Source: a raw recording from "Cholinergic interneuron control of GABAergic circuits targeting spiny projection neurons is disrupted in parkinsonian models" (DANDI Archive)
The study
The authors ask how striatal cholinergic interneurons, which release acetylcholine, act on GABAergic interneurons that regulate spiny projection neurons, and compare healthy mice with mouse models of Parkinson's disease.

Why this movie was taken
It is one of many repeated trials imaging electrically evoked acetylcholine release in control and Parkinson's-model mice; it was not chosen for what it shows. This is a control male C57BL/6 mouse (mouse 3, slice 1, field 1, trial 2), in a live 280 µm sagittal striatal slice. Two-photon imaging (920 nm) shows GRAB-ACh3.0, a membrane sensor that brightens when it binds extracellular acetylcholine. Left: fluorescence, fixed contrast. Right: dF/F against the 3 s before the pulse, -20% (black) to +150% (white). The scanned disc is 50 µm across; black corners and central dot are unscanned, and fine flicker is photon noise. The clip runs 0 to 8.477 s, 166 frames about 0.05 s apart. A single electrical pulse is logged at 4.95 s, from a bipolar electrode outside the field. Frames are smoothed over three frames and in space, with no motion or bleaching correction. Any drug treatment in this trial is not given here.

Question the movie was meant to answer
Does sensor fluorescence change around a single electrical pulse in control striatum and, if so, when, where and for how long?

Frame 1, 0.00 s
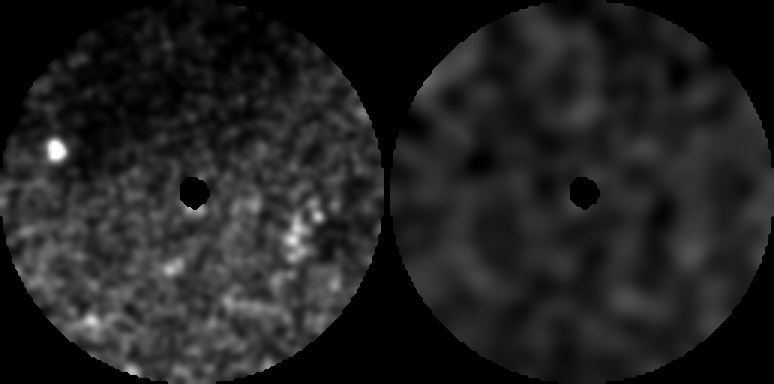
Striatal tissue at rest fills this field: a dense felt of neurites whose membranes carry GRAB-ACh3.0, a sensor built on a muscarinic receptor, so its fluorescence reports acetylcholine arriving at the cell surface. Cholinergic interneurons are only about 1-2% of striatal neurons, but other work shows that their axons branch profusely and that many fire spontaneously even in slices. Acetylcholine released from those axons reaches nicotinic receptors on GABAergic interneurons and muscarinic receptors on many cells, including autoreceptors that restrain release, until acetylcholinesterase breaks it down. The coming pulse should excite local axons directly and test how much transmitter they release, how far it spreads and how quickly it is cleared.

Nearly five seconds before that pulse, the neuropil shows a fine-grained, uneven baseline. Sensor-bearing membrane is plentiful through most of the disc but sparse in a broad zone along one edge, probably a myelinated fibre bundle or a large unlabelled cell body. The compact, very bright spot beside that zone may be a strongly expressing process or autofluorescent material; baseline brightness alone does not mean more acetylcholine. dF/F stays low, with faint patches no larger than expected from photon noise, so no release event is evident, although steady tonic acetylcholine would be hidden in the baseline.

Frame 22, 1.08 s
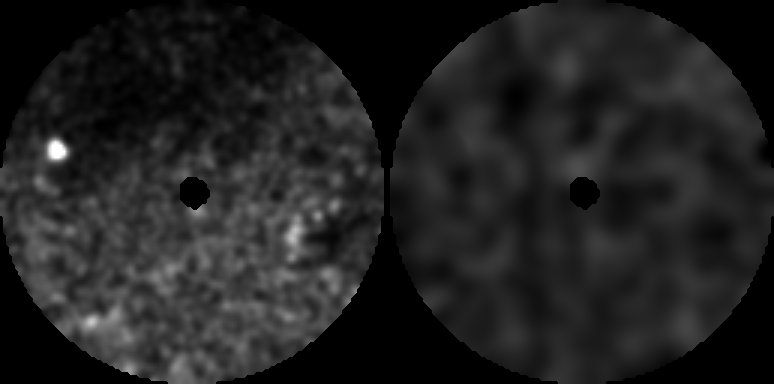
The striatal neuropil stays at rest through this first second, with no acetylcholine transient that stands out from photon noise. The faint dF/F patches move from place to place between neighbouring frames, and none persists or spreads as a release event should. Cholinergic interneurons in other slice recordings often fire at a few spikes per second, so some axons here may well be active. Unsynchronised release from scattered varicosities, quickly hydrolysed by acetylcholinesterase, would probably be too small to see in single frames.

Because dF/F is referenced to the 3 s before the pulse, the tissue average of about +5% over this second means that the sensor starts slightly brighter than its later baseline. Mild bleaching under the scanning laser is the likeliest reason; a slow fall in tonic acetylcholine could look the same, but a large change is excluded. The bright compact spot, the sensor-poor zone and a smaller dark pocket bordered by bright puncta, perhaps a soma or thick unlabelled process, all hold their places, so the tissue is steady.

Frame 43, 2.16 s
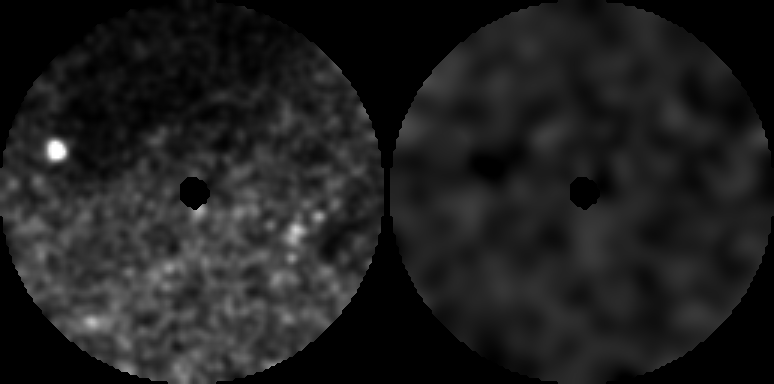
The cholinergic network still produces no resolvable acetylcholine transient, and the striatal neuropil stays at its resting sensor level. Two dF/F patches on the side of the field away from the compact bright spot, near 40% at 1.44 s, are the most event-like change. They sit among equally marked dips, and they rise and fall symmetrically, vanishing within about 0.1 s. That is how one noisy scan looks after three-frame smoothing; a real local release should rise quickly and then trail off in place as acetylcholine is cleared and leaves the sensor. Photon noise is the likelier source.

The absence of a field-wide rise also suggests that the local cholinergic axons did not fire together strongly enough to be seen here. Asynchronous pacemaking, with acetylcholinesterase clearing each small release, remains compatible with this flat signal but is not demonstrated by it. From about 1.95 s the tissue is supplying the reference baseline itself, and it enters that window without a visible transient still decaying.

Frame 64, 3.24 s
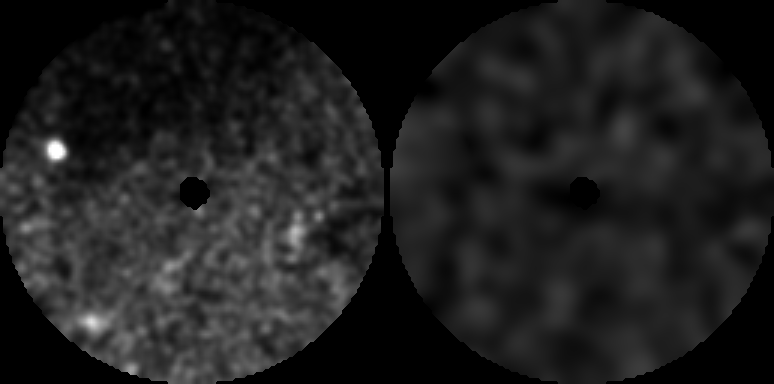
The striatal neuropil remains at rest, with no acetylcholine transient between 2.16 and 3.24 s. The clearest brightening, a small patch at 3.08 s on the rim of the sensor-poor zone, is gone by 3.24 s. Few photons come from that zone, so the same photon noise makes a larger fractional change there, and this patch needs no release to explain it.

These frames lie inside the 3 s reference window, so their average dF/F is pulled toward zero by construction and cannot show whether tonic acetylcholine is high or low. A brief synchronous burst would still stand out above that average, and none does. Any spontaneous firing of the cholinergic interneurons is therefore probably too sparse or too scattered to resolve here. The receptor-based sensor is not visibly saturated by resting transmitter in the frames, but only the response to the pulse can test how much room it has to brighten.

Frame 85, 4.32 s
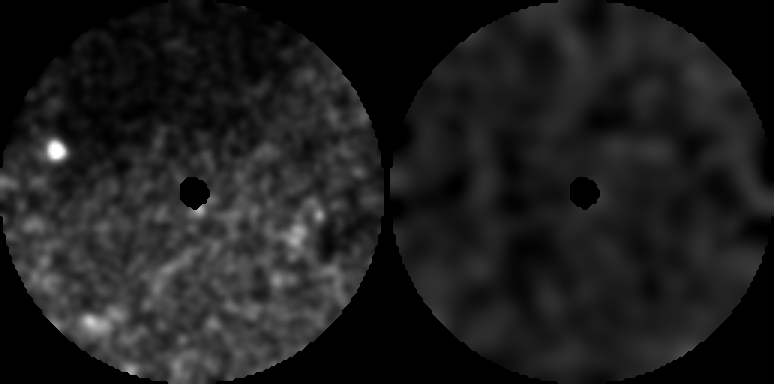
The striatal neuropil is still at rest about 0.6 s before the pulse, with no acetylcholine transient between 3.24 and 4.32 s. Two faint dF/F patches near the scan centre at 3.96 s, at 20-25%, appear and lose their shape within two or three frames. Such short lives alone could not exclude very small releases, but the patches are matched by dips of similar size and leave no trailing fade, so photon noise is the simpler explanation. The puncta beside the dark pocket flicker in baseline fluorescence but keep their positions, with no lasting dF/F rise around them to mark them as active release sites.

This quiet matters for what follows. In other striatal slices, a recent synchronous burst depresses the next release, partly through muscarinic autoreceptors on cholinergic axons. No such burst is visible here, so the axons probably meet the pulse without that recent depression, although ongoing tonic acetylcholine could still be restraining them unseen.

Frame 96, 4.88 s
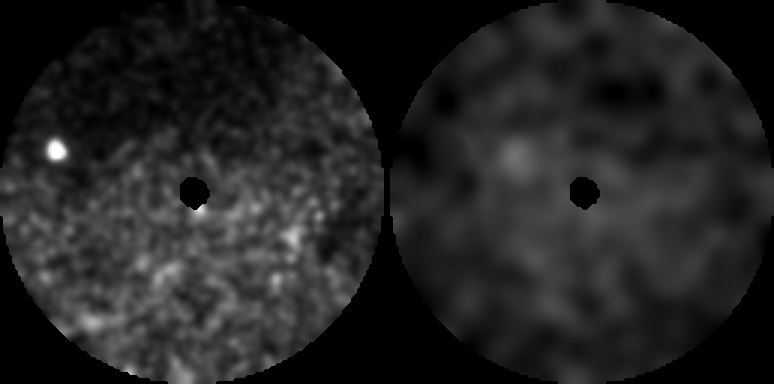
The striatal neuropil stays at rest until 4.83 s, then at 4.88 s it shows what may be the first trace of evoked acetylcholine. dF/F lifts by 10-20% in sensor-rich tissue around the middle of the disc, but the outer rim is still at baseline and the sensor-poor zone stays mixed, with dips. This joint rise is unlike the earlier scattered noise patches, although it is small and seen in only one frame here.

The label precedes the logged pulse at 4.95 s, but the axons need not have fired early: three-frame smoothing mixes in the next scan, which probably spans the pulse. If each scan reaches the middle of the disc last, only the middle would yet carry the response; other control slices imaged the same way show this same middle-first pattern, so it probably does not mean that release began there. If the pulse is the cause, many cholinergic varicosities are probably releasing together, as expected when axons are excited. The brightest patch, at about 50% between the compact spot and the scan centre, could be a nearby release site or noise; whether the rise persists will decide.

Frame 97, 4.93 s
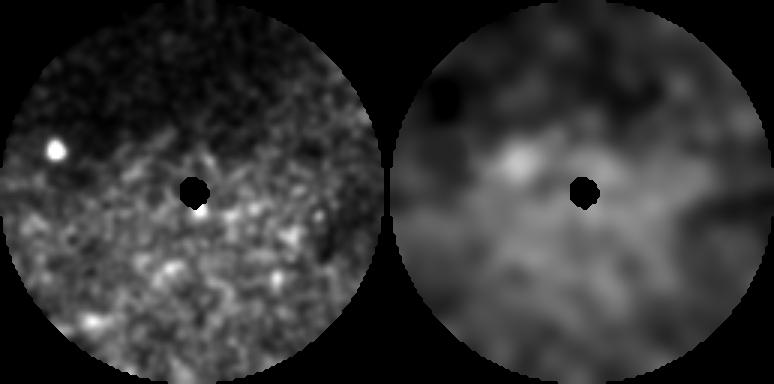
The evoked acetylcholine release is now clear: dF/F across most of the sensor-rich neuropil has climbed within one frame from a faint lift to roughly 20-55%, and the raw fluorescence of the same membranes brightens with it. This supports the tentative reading at 4.88 s. Because smoothing shares scans between neighbouring frames, the true rise is probably steeper and fits the pulse logged at 4.95 s.

The tissue round the middle of the disc is well ahead of its rim, but this is unlikely to be acetylcholine spreading outward. Other control slices show the same ring-by-ring lag in the same scan geometry, so each scan probably samples the rim before the pulse and the middle after it. Acetylcholine would diffuse only about 10 µm in 50 ms, even without acetylcholinesterase, so one point source could not fill tens of micrometres this fast. More likely, the pulse fired many cholinergic axons, opening calcium channels in varicosities scattered through the tissue.

The patch between the compact spot and the scan centre has grown to about 100%, making a local hotspot more plausible, although the shared scans make this weak confirmation. The sensor-poor zone and the area round the puncta and dark pocket respond less.

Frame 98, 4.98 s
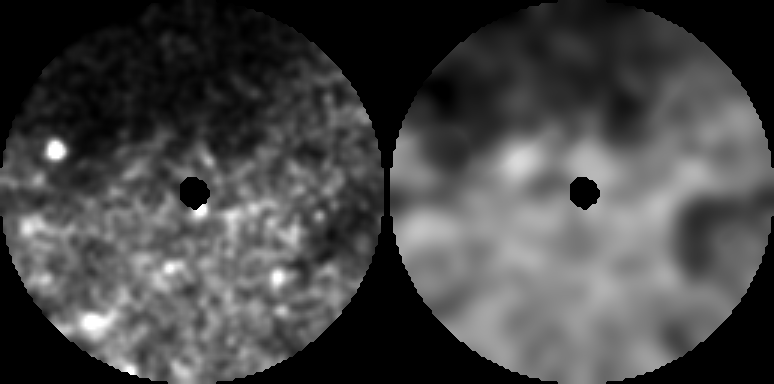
The sensor is still loading with acetylcholine: dF/F across the sensor-rich neuropil has risen from about 20-55% to roughly 60-80%. A single pulse probably drives most vesicle release within milliseconds. The continued climb therefore need not mean continued release; GRAB-ACh3.0's activation time, local diffusion and the three-frame smoothing can all stretch it.

Tissue near the edge below the compact spot, low at 4.93 s, has caught up with a new patch near 100%. Its delay is shared by the whole rim and probably reflects when each part of the disc was scanned. The hotspot between the compact spot and the scan centre has stayed in place and reached about 120%, which strengthens the case for dense release sites or especially responsive membrane there.

The compact spot itself barely changes in dF/F, which favours autofluorescent material, although detector saturation could also hide a response. The sensor-poor zone responds weakly, and so does a crescent covering the bright puncta beside the dark pocket. Those puncta are among the brightest material in the baseline but gain almost nothing, so dim signal cannot explain their weakness.

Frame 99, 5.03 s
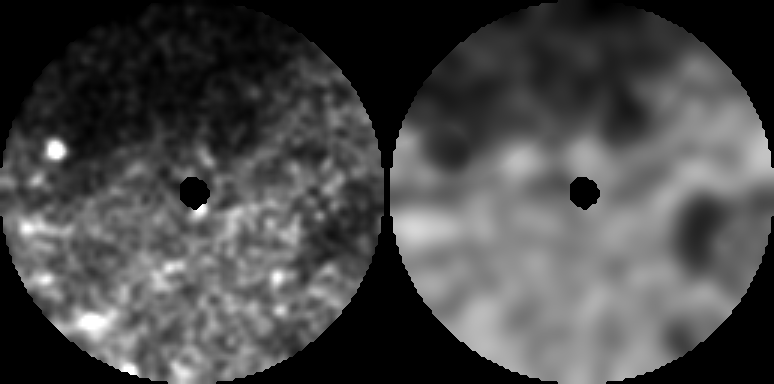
The neuropil's acetylcholine response is levelling off: dF/F across the sensor-rich tissue is about 65-80%, after two steep frames. Around 80 ms after the logged pulse, sensor activation is probably being balanced by diffusion and acetylcholinesterase, with little new release. Sensor saturation could also flatten the curve, but the patches still exceeding 100% argue against a ceiling at this level.

The balance of bright patches is shifting. The one between the compact spot and the scan centre has slipped to about 100%, while tissue at opposite edges has reached about 110-120%. The rim probably peaks a frame later here because of scan order, so this shift need not mean that release has moved.

The weak area is now a well-defined oval roughly 8-10 µm long, near 10% or less. It lies over the bright puncta and the inner margin of the dark pocket; the dark centre of the pocket does brighten, at about 40% in dF/F. Bright puncta that barely respond are probably autofluorescent granules, or sensor held inside a cell where released acetylcholine cannot reach it, perhaps in a soma filling the pocket. In the sensor-poor zone the little fluorescence present rises by about a quarter, somewhat more than dF/F suggests because dim tissue is damped there.

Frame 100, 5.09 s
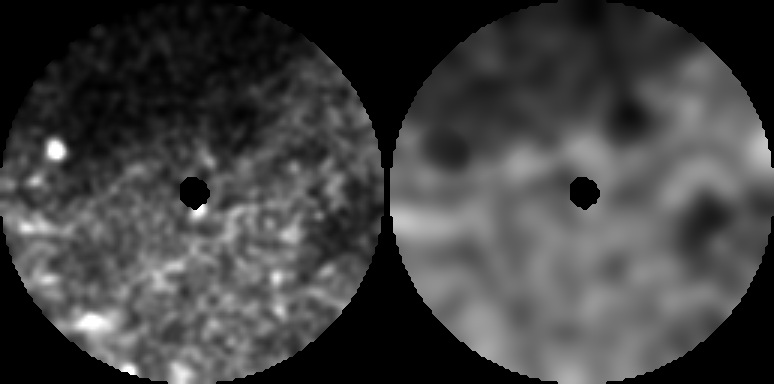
The neuropil's acetylcholine signal has started to fall, about 140 ms after the logged pulse: dF/F in most sensor-rich tissue has slipped from roughly 65-80% to about 50-65%. The drop is shared across the field, with no front retreating from one side, as expected if diffusion and acetylcholinesterase are clearing transmitter locally throughout the tissue. In other striatal slices, inhibiting acetylcholinesterase prolonged this sensor's single-pulse signal without changing its peak (PMC13449880), so hydrolysis probably helps set the fall. Unbinding from the sensor may slow it further, so free acetylcholine may already be much lower than the remaining fluorescence suggests. One frame of decline cannot separate these steps, and three-frame smoothing blurs the exact peak.

The patch between the compact spot and the scan centre fades in place to about 85% but still exceeds its surroundings, keeping a local hotspot possible. The compact spot remains weakly responsive. The oval over the puncta beside the dark pocket stays near baseline and in the same place, although its outline shifts slightly with noise, so this weakness is probably a lasting property of the structure.

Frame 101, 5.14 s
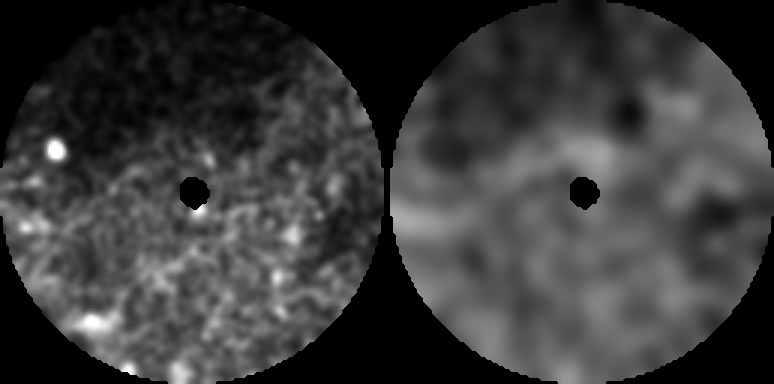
The striatal neuropil keeps clearing its evoked acetylcholine signal: across most sensor-rich tissue, dF/F has fallen from about 50-65% to 40-50%. A second consecutive drop makes this a real decay, and about 190 ms after the logged pulse the response is already near 60% of its peak. The whole neuropil dims without a spreading or retreating front, consistent with acetylcholinesterase and diffusion acting throughout it and no sustained release large enough to hold the sensor up.

The patch between the compact spot and the scan centre has dropped to about 65%, while tissue beside the scan centre and near the edge below the compact spot still holds roughly 80%. The pattern of stronger and weaker tissue broadly matches the one at 4.98 s, although these two frames share no scans, so the unevenness is not just photon noise. Uneven release, slower local clearance or membranes with different sensor gain could each produce it.

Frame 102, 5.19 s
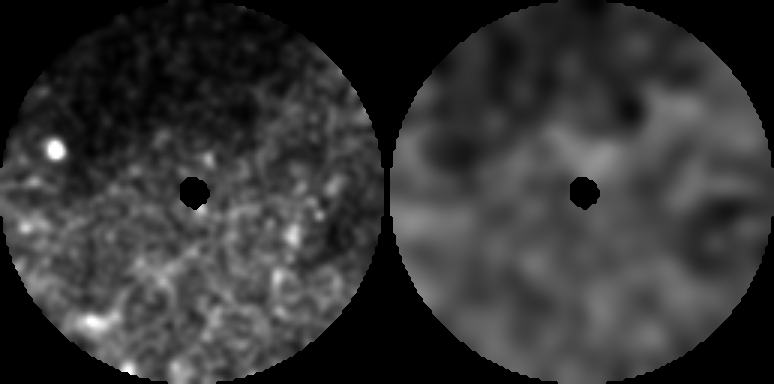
The striatal neuropil is still clearing its evoked acetylcholine signal, but each step down is getting smaller: most sensor-rich tissue has gone from about 40-50% to 30-40% dF/F. Falling by a similar fraction each frame is what a roughly exponential decay would give, with a time constant near 0.2 s. About 240 ms after the logged pulse, free acetylcholine may already be mostly hydrolysed, leaving sensor unbinding to set much of this pace, though the frames cannot separate the two.

The patch between the compact spot and the scan centre is now only slightly brighter than its surroundings, near 45%, but it keeps about the same proportional lead as at 5.03 s. That fits a place with more transmitter or more responsive membrane fading on the same clock as its neighbours. The remnants beside the scan centre and near the edge below the compact spot persist at roughly 60-75%; the second has stood out since 5.03 s, across scans that do not overlap, so it is not all noise, but slow local clearance remains a guess. The compact spot sits near baseline, again favouring autofluorescence over sensor-bearing membrane.

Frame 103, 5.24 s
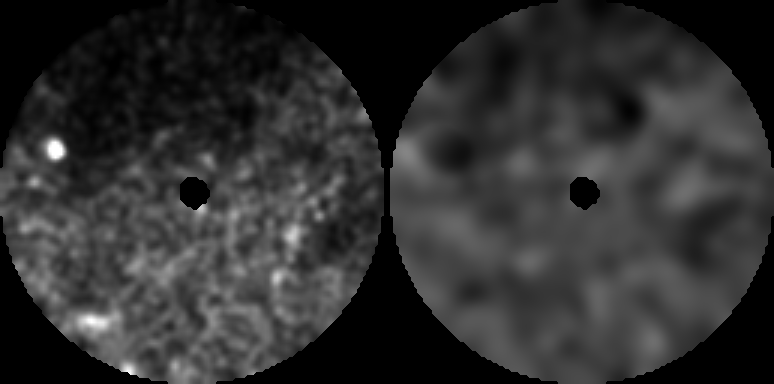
The striatal neuropil continues to lose its evoked acetylcholine signal on the same course: most sensor-rich tissue has fallen from about 30-40% to 20-35% dF/F, averaging near 27%, roughly 290 ms after the logged pulse. The step is smaller in absolute terms but about the same fraction as those before it, so clearance has not slowed. The tissue is still above its resting level, probably because some sensor remains bound while acetylcholinesterase removes the last free transmitter.

The remnants beside the scan centre and near the edge below the compact spot have dropped to about 35-45%, faster than the surrounding tissue. This weakens the idea of slow local clearance there, although it does not undo their stronger response nearer the peak. A patch at about 50% beside the dark pocket is no more secure.

No second rise interrupts the decay, so any later firing of cholinergic axons has been too weak or scattered to rebuild the signal. The compact spot is back at baseline, again unlike responsive membrane.

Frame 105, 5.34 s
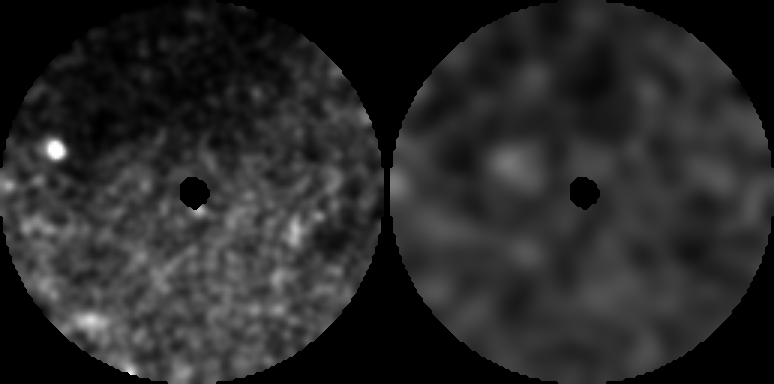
The striatal neuropil has lost most of its evoked acetylcholine signal about 390 ms after the logged pulse: typical dF/F in sensor-rich tissue has dropped from about 20-35% to 10-20%, and its raw fluorescence has dimmed too. Decay from the peak with the roughly 0.2 s time constant I estimated would leave nearly this much, so one smooth decline still describes the tissue. Acetylcholinesterase has probably removed most of the released transmitter, with the remaining sensor still unbinding; the frames cannot tell these apart.

One patch between the compact spot and the scan centre runs against the trend, brightening over successive frames to about 55-60% at its brightest point. It sits at or beside the earlier hotspot, so a small late release there could do this, but the patch borders photon-poor tissue, neighbouring frames share scans, and resting noise at this spot makes excursions nearly as large. Noise is likelier unless it lasts. The surrounding tissue shows no renewed release.

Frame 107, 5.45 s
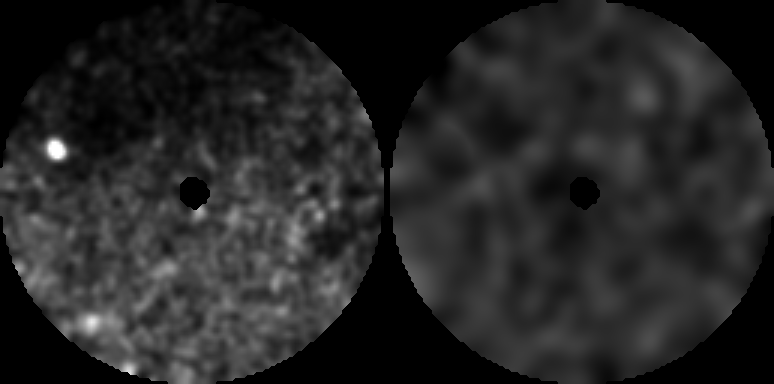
The striatal neuropil has nearly returned to its resting acetylcholine signal about 500 ms after the logged pulse: typical dF/F in sensor-rich tissue has eased from about 10-20% to 5-15%. This still fits the roughly 0.2 s decay, so clearance by acetylcholinesterase and sensor unbinding need no late release to explain them.

The bright patch between the compact spot and the scan centre has weakened to about 40% by 5.39 s and hardly differs from its surroundings now. It faded faster than the field-wide signal did, so the late release I considered at 5.34 s is unlikely. A small patch at the rim of the sensor-poor zone lasts two frames, but those share scans and few photons.

In other work, cholinergic interneurons often pause after synchronous activation. If tonic acetylcholine contributes to this baseline, such a pause could pull the sensor below it; no field-wide undershoot is visible yet, though residual bound sensor could mask one.

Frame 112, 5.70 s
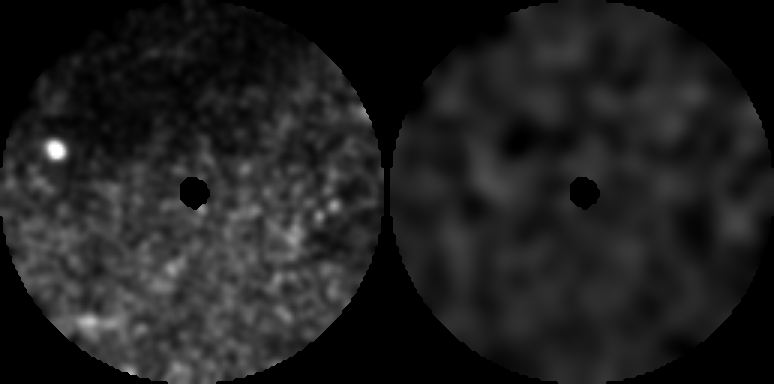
The striatal neuropil has essentially returned to its resting acetylcholine signal about 750 ms after the logged pulse: typical dF/F in sensor-rich tissue has slipped from about 5-15% to roughly 0-5%. The roughly 0.2 s decay would leave only about 2% by now, so one brief release followed by acetylcholinesterase clearance and sensor unbinding probably accounts for the whole response, with no visible slow tail.

The patch at the rim of the sensor-poor zone is gone by 5.55 s. A faint patch between the compact spot and the scan centre, near 20-25%, lasts from 5.60 to 5.70 s, but it lies beside a dip in photon-poor tissue and smoothing links these frames, so it is weak evidence of renewed release.

With little bound sensor left to mask it, a large field-wide undershoot now looks unlikely. A cholinergic pause could still lower tonic acetylcholine by an amount too small to resolve in single frames.

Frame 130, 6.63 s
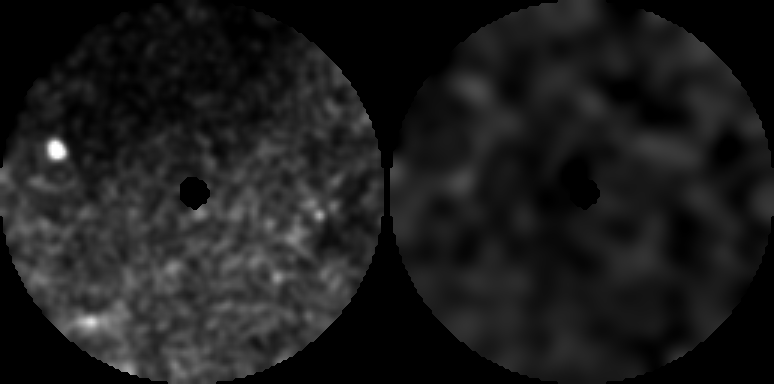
The striatal neuropil stays near its resting acetylcholine signal from about 0.75 to 1.7 s after the logged pulse, with no second field-wide rise. The released transmitter has apparently been cleared, and any resumed firing of cholinergic axons is too weak or scattered to resolve. The faint patch between the compact spot and the scan centre loses its shape by 6.01 s, so it gives no support for renewed local release.

By 6.63 s, much of the sensor-rich tissue is slightly dimmer than at 5.70 s, about 3% below the reference baseline. A cholinergic pause lowering tonic acetylcholine could do this, as could autoreceptor restraint of release, but the tissue had already dimmed slowly from about +5% to -2% before the pulse, and this level lies close to a continuation of that drift. Mild bleaching is therefore the simpler reading, and no undershoot needs to be invoked. The dip beside the scan centre appears only in this last frame and is probably noise. The puncta by the dark pocket hold their places, arguing against gross tissue movement.

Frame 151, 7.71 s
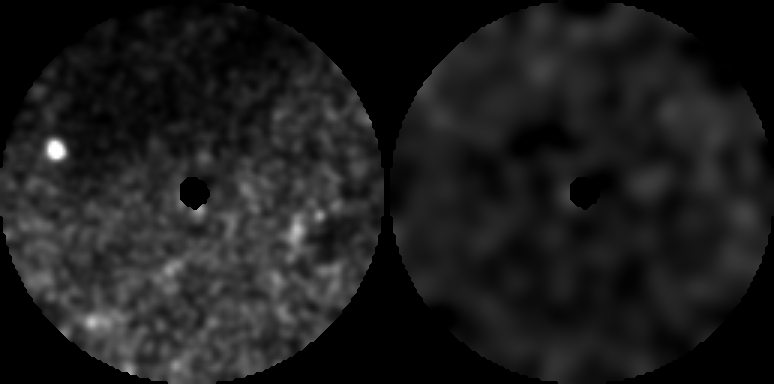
The striatal neuropil holds at its resting acetylcholine signal from about 1.7 to 2.8 s after the logged pulse, with no second release event. The slight field-wide dimming I raised at 6.63 s persists: sensor-rich tissue stays about 2-3% below the reference baseline, with frame-to-frame wander of about 1%. It neither deepens sharply nor recovers as a transient pause in cholinergic firing would, and it lies on the slow decline already present before the pulse, so mild bleaching remains the simpler explanation. A small change in tonic acetylcholine could still be hidden within it.

The dip beside the scan centre was gone by 6.78 s. Another appears on the photon-poor side at 7.35 s, is absent at 7.50 s and returns nearby at 7.71 s, as noise would. Faint bright patches move just as freely. Cholinergic axons may have resumed scattered firing, with acetylcholinesterase keeping each release below detection, but the frames cannot show this.

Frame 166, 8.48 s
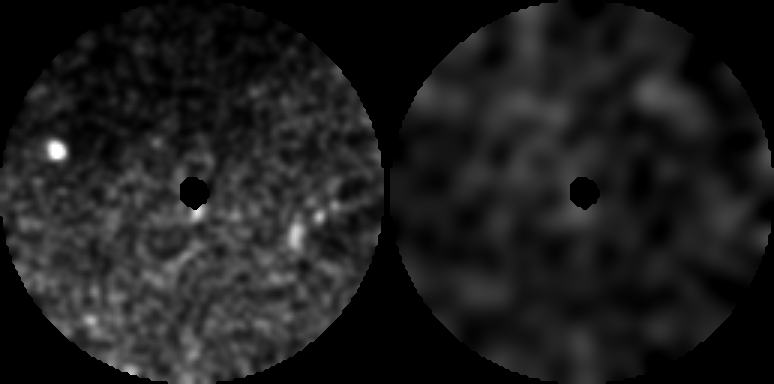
The striatal neuropil stays at its resting acetylcholine signal to the end of the movie, about 3.5 s after the logged pulse, with no second field-wide release. A bright dF/F patch near the rim of the sensor-poor zone reaches nearly 40% at 8.48 s, but dips deepen in the same frame. The last frame probably averages fewer scans, so extra photon noise explains both better than local release.

Across the trial, one pulse gave one transient: nearly synchronous throughout the sensor-rich tissue once scan order is allowed for, peaking within about 0.1 s and essentially gone by 0.75 s. That pattern fits many cholinergic varicosities releasing together, then clearance by acetylcholinesterase and diffusion, with sensor unbinding shaping the fall. The tail, steady at about 3% below the reference on the slow drift seen before the pulse, shows no prolonged release or large lasting change in tonic acetylcholine, though sparse pacemaking or a small pause could be hidden. This single trial cannot tell how autoreceptors shaped the release, nor show how GABAergic interneurons responded.

